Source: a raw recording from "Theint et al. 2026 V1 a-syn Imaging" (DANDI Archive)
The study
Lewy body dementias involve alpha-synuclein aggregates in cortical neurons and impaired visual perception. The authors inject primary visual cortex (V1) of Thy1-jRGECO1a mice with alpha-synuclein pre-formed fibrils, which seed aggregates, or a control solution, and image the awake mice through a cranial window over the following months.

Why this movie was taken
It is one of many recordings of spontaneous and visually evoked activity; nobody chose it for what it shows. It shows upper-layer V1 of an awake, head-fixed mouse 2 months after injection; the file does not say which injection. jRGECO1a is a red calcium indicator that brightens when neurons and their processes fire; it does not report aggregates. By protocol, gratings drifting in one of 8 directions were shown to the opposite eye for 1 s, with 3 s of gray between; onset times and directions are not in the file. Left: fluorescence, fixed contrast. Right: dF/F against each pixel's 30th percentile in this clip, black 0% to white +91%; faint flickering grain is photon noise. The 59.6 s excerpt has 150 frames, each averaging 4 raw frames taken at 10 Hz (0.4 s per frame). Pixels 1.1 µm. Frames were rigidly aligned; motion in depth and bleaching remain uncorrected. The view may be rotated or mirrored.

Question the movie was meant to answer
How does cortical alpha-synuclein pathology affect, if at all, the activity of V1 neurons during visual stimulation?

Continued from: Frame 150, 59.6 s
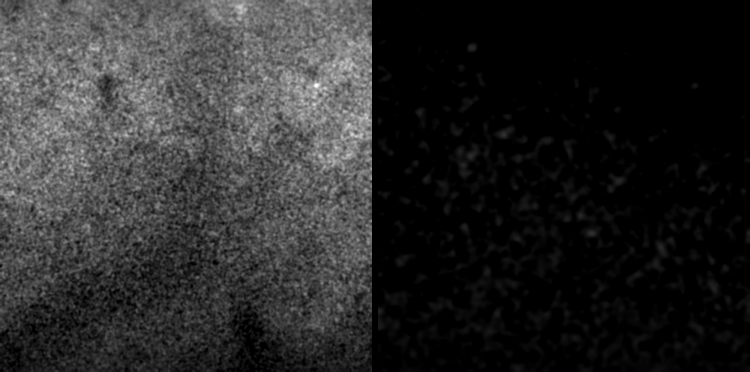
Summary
Upper-layer V1 neurons fire when thalamic, local and arousal-related inputs depolarise them. Calcium enters their dendrites and axons, brightens jRGECO1a, and is then cleared. Here activity appeared mainly as shared neuropil signal. It rose on a 4 s cycle, with steps peaking at 0.8, 4.8, 8.8, 16.8, 20.8, 24.8, 28.8, 32.8, 36.8, 40.8, 44.8, 48.8 and 56.8 s, 13 of 15 cycles. The other two were masked by sustained activity (12.8 s) or the end of a large event (52.8 s). This is the period of the gratings. Another grating recording from this mouse and one from a different mouse show it too, but a black-screen recording of this mouse, four months later, does not. Evoked brightness was about six times larger in bright than in dark tissue, so screen light is not the main source. Visual drive is therefore probable.

Extra rises fell between cycles, for example at 10.4, 18.8, 31.6 and 51.2 s, and probably reflect arousal or spontaneous firing. Losses within one frame at 5.2, 19.2 and 38.4 s lie near what this sensor can follow, because its half-decay in Thy1-jRGECO1a V1 is about 0.11–0.18 s [PMC6181368]; movement in depth may add to them. At 52.0–52.4 s the whole patch brightened by almost 60% with its fine texture largely preserved, then fell below baseline. A network burst is the likelier cause, with movement not excluded. Small foci often rose fast and faded over about a second in one place. They include a soma-sized structure at 36.8–38.4 s, one at 47.6 s, and a ring-shaped probable soma at 56.8–57.6 s.

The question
This movie does not answer the question. The injection is unknown, aggregates are not labelled, and there is no identified control, so neither normal nor altered activity can be assigned to alpha-synuclein. It gives good but indirect evidence that this V1 tissue responds to gratings: a shared signal locked to the 4 s cycle, without onset times to confirm it. Response size varied, from steps of about 6–12 points in most later cycles to more than 20 at 4.8, 8.8, 16.8 and 36.8 s, and cannot be interpreted without direction, arousal and depth-motion measurements. Few resolvable neurons also prevent measuring single-cell tuning. An answer needs identified fibril and control mice, stimulus logs and motion-corrected somatic responses.

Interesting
1. The patch brightened as one for about 0.8 s at 52.0–52.4 s and then fell to 16% below baseline by 54.0 s. A second recording from this mouse contains a similar sequence: two bright frames near +35%, collapse in one frame, then several seconds below baseline. An arousal-driven burst followed by suppression would fit, as would an epileptiform-like discharge of the kind seen in some other calcium-sensor lines [PMC5604087]. Cortex seeded by fibrils injected into the striatum was hyperactive nine months later in other work [PMC8643497], but the injection here is unknown. Confidence that firing contributes is moderate; confidence in any cause is low. Field potentials, running speed and a calcium-insensitive marker would separate these from movement.

2. Some structures were out of step with the neuropil. One near the field edge stayed about 25% above its surroundings at 23.2–24.8 s while the haze was dark. Another was bright at 47.6 s with its surroundings at baseline, and one site beside the central shadow lit up at 6.4, 18.8, 19.6, 42.4, 46.4 and 48.0 s. Individual neurons or dendrites may receive private input. Confidence is moderate, because onset is typically faster than decay and places recur. Fast volumetric imaging with a static marker would test it.

3. Shared responses were large in the first 19 s and smaller later. Falling arousal, adaptation to repeated gratings, or different directions could explain this, as could slow drift in depth or bleaching. Confidence is low. Aligning many trials to direction, pupil size and running would separate these.

